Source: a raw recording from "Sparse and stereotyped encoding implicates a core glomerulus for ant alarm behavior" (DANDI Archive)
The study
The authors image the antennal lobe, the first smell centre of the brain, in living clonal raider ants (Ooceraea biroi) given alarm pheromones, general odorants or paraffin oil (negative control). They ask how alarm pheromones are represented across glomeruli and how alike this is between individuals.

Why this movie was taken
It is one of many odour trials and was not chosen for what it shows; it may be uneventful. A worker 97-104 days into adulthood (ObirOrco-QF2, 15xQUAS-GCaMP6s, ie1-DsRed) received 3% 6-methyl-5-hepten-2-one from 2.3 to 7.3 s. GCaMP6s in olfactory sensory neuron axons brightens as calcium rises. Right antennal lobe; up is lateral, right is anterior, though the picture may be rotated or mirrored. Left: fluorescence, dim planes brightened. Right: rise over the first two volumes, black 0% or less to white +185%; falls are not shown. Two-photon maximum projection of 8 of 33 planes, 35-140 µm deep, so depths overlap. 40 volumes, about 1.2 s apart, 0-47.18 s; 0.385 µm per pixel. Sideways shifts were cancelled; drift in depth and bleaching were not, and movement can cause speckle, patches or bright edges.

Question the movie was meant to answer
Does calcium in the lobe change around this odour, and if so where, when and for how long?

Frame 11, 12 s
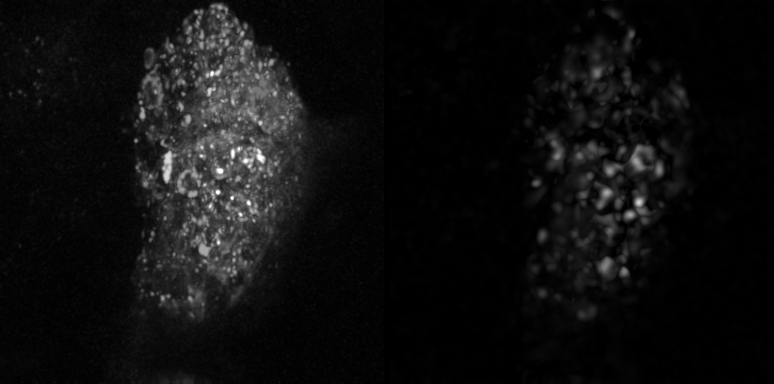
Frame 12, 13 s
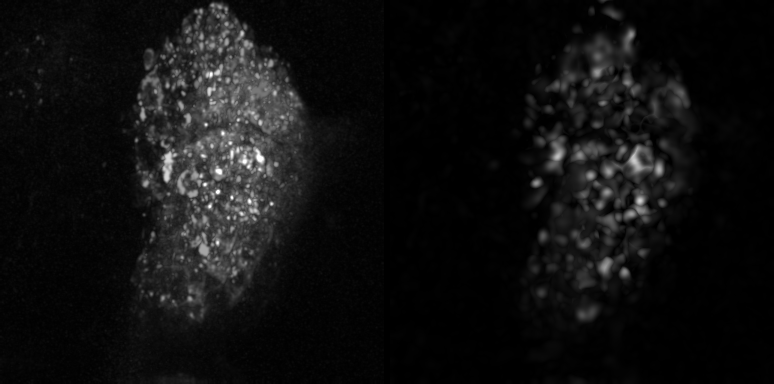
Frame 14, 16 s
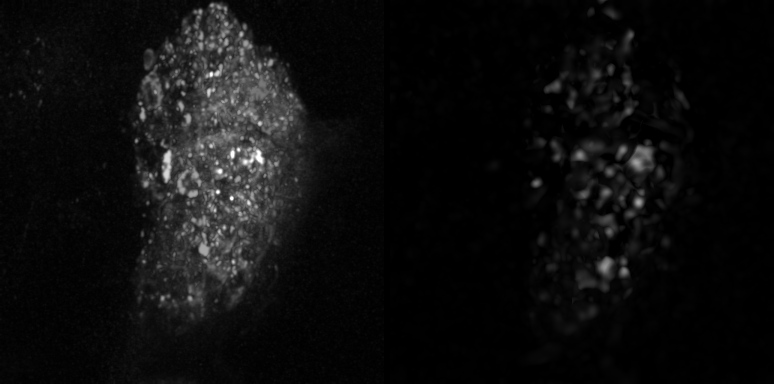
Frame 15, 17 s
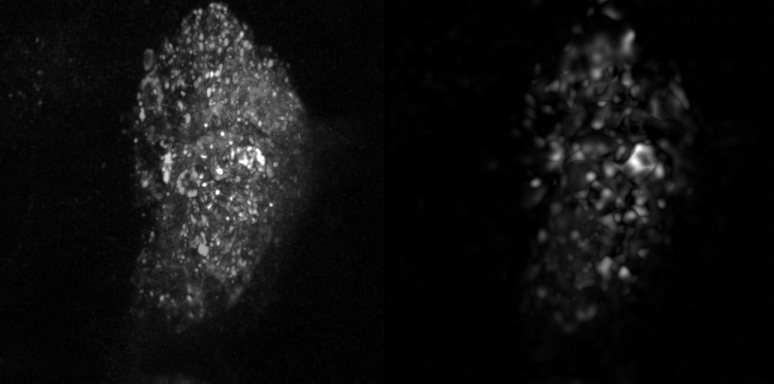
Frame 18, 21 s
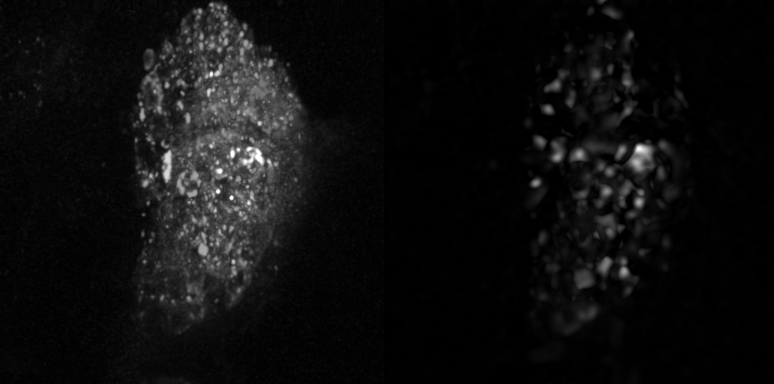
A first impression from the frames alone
One glomerulus turns on late and its sensory axons hardly decay for about 35 s. Seen: a faint ring-shaped rise at 8 s and a faint cluster at 10 s precede a clear ring at 12 s. It reaches near full brightness by 17 s and stays there through both lobe positions to 47 s, with no obvious fall. Known: GCaMP6s decays over seconds at most, so a calcium plateau this long needs continued entry or very slow clearance. Inference: lingering ketone, prolonged receptor firing, loss of presynaptic inhibition or a self-sustained terminal state could each hold it. The notes treat the onset as 11-12 s, but movement may hide an onset nearer 8 s. Slow depth drift could add to the plateau.

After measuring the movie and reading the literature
One ant smell-centre unit switches on late, lingers
In four of four recordings from two ants given a five-second puff of one alarm pheromone, a similarly placed smell-processing unit brightened around or after the end of the puff and was still raised half a minute later, but no odour-free control was available and the cause is untested.

What is missing comes first: there is no paraffin-oil movie, odour measurement or 3D registration, so cause and mechanism are untested.

What is seen is solid in the main movie. In raw fluorescence a cluster of axon terminals, hardly visible through frame 9, appears at frames 10-12 and persists to frame 40. Relative to the rest of the lobe it climbs from zero at 9.7 s to +0.38 at 12 s, steps again near 16-17 s, and ends at +0.82.

The lobe moves between two states and about half the raw rise follows that. The projection samples planes 15 um apart, so tissue moving into a plane can look like activation. Movement is not enough, however: between frames in matched position the ring is 1.52 times brighter late, a typical spot 0.99, and the ring holds the largest change in the lobe. Frames with little clipping show no fall from 21 to 47 s. The 8.5 s rise is mostly position.

A late rise still raised near the end is present in 4 of 4 trials with this ketone, from 2 ants. In three of the four the ring is the largest late change in the lobe. The same ant's repeat is weaker: the ring steps at 14.5-16 s, but other spots step more. Near-absence of decay holds in only 1 of 4; the others sag partly. With 4-methyl-3-heptanol the same ant shows a small rise, gone by about 30 s. That the ring is the same glomerulus in both ants is judged by place and shape.

The lateness is less odd than it looks. Alcohol responses on this rig begin at 7-10 s, and the group's Methods take frames 9-14 as the peak window. Duration is the stranger part, since large alcohol-evoked spots halve in 11-14 s.

Lingering odour is the simplest cause. Against it, another spot in the main movie switches on early and fades (0.82, position-matched) while the ring stays on; a single falling concentration predicts last on, first off. That is inference, and receptors may differ. Prolonged firing, loss of inhibition or slow clearance remain possible. So does spontaneous activity: a few other spots also turn on late and hold, including in the heptanol movie, and the ring's onset varies from about 8.5 to 16 s.

The source paper could not be opened, and may plot this. The nearest paper opened shows prolonged, glomerulus-specific responses in Drosophila receptor axons, over seconds. I call this a real response of a known kind, repeated in 2 ants, unusually long, with undecided cause.

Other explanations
(1) Lingering odour in the rig or on the antenna, about 40% as the main cause. For: slow rises, other plateaus in the same trials, no odour measurement. Against: in the main movie spot (249,203) is up by 4-8 s and fades while the ring stays up (dF/F about 118 to 10-15; position-matched ratio 0.82 against the ring's 1.52). One falling concentration predicts last on, first off (inference; receptors may differ).
(2) Prolonged receptor firing, lost presynaptic inhibition or slow calcium clearance, about 30%. For: spot-specific, repeated. Against: nothing here separates these from (1).
(3) Spontaneous or ongoing plateaus, about 20%. For: other spots also turn on late and hold: besides the ring, about 1-2 in main, 3 in rec_15992991, 2 in the heptanol movie and 2 in rec_16000812 by one threshold (some may be movement); onsets scatter to 21-29 s in places. The ring's own onset also varies between trials from about 8.5 to 16 s, and heptanol gives a small rise there too. Against: it turned on in 4 of 4 trials of this odour, all within 8-16 s.
(4) Movement, depth drift or the projection alone, about 7%. Could do it in principle: a maximum over planes 15 um apart can reveal a glomerulus that moves into a sampled plane, and about half the main movie's raw rise is such movement. In the second ant the ring dims about 15% with a position shift before rising, inflating the ratios to frames 5-7. Against: matched ratios above, and 1.39 against frames 1-2 in rec_16000812.
(5) Bleaching, clipping or display scaling, under 3%: bleaching goes the other way; unclipped frames do not fall.

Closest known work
Nearest opened: PMC5960692 (opened in parts): Drosophila receptor-neuron axons show reproducible on, off and prolonged calcium responses outlasting a 10 s odour. Same kind; differs in species, odours, and the passages read speak of several seconds. What is left as new: an ant, this ketone, and a rise lasting 30 s or more at one place in 2 ants.
PMC11265976 (opened in parts): same species, line and rig, glomerular time series; other odours; no passage found on such a plateau.
PMC10334690 (could not be opened): source paper; unknown.
PMC13733831 (abstract only): spontaneous calcium events in O. biroi sensory neurons, with longer events by mid-metamorphosis; pupae, not 3-month adults. Bears on rival 3.
PMC10299490 (abstract only): links between honeybee glomeruli without stimulation.
'Supersustained' Drosophila receptor responses are recalled from memory; a check did not find the paper, so this is only a lead.

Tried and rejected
Automatic single-step search for spontaneous on/off events was too noisy from movement and edges; it missed the main ring, so it fails its positive control and is not counted. A pre-stimulus event test is impossible with two baseline volumes. Whole-image matching between ants failed (correlation 0.10-0.17), so homology rests on place and shape. Whole-lobe dF/F follows position and was rejected. Lobe-wide step fit after regression on position put the largest steps in the ring (0.45-0.63 against a 99th percentile of 0.38). Against my reading: in rec_15992991 the ring's step is below the lobe's 99th percentile and two other spots step more.

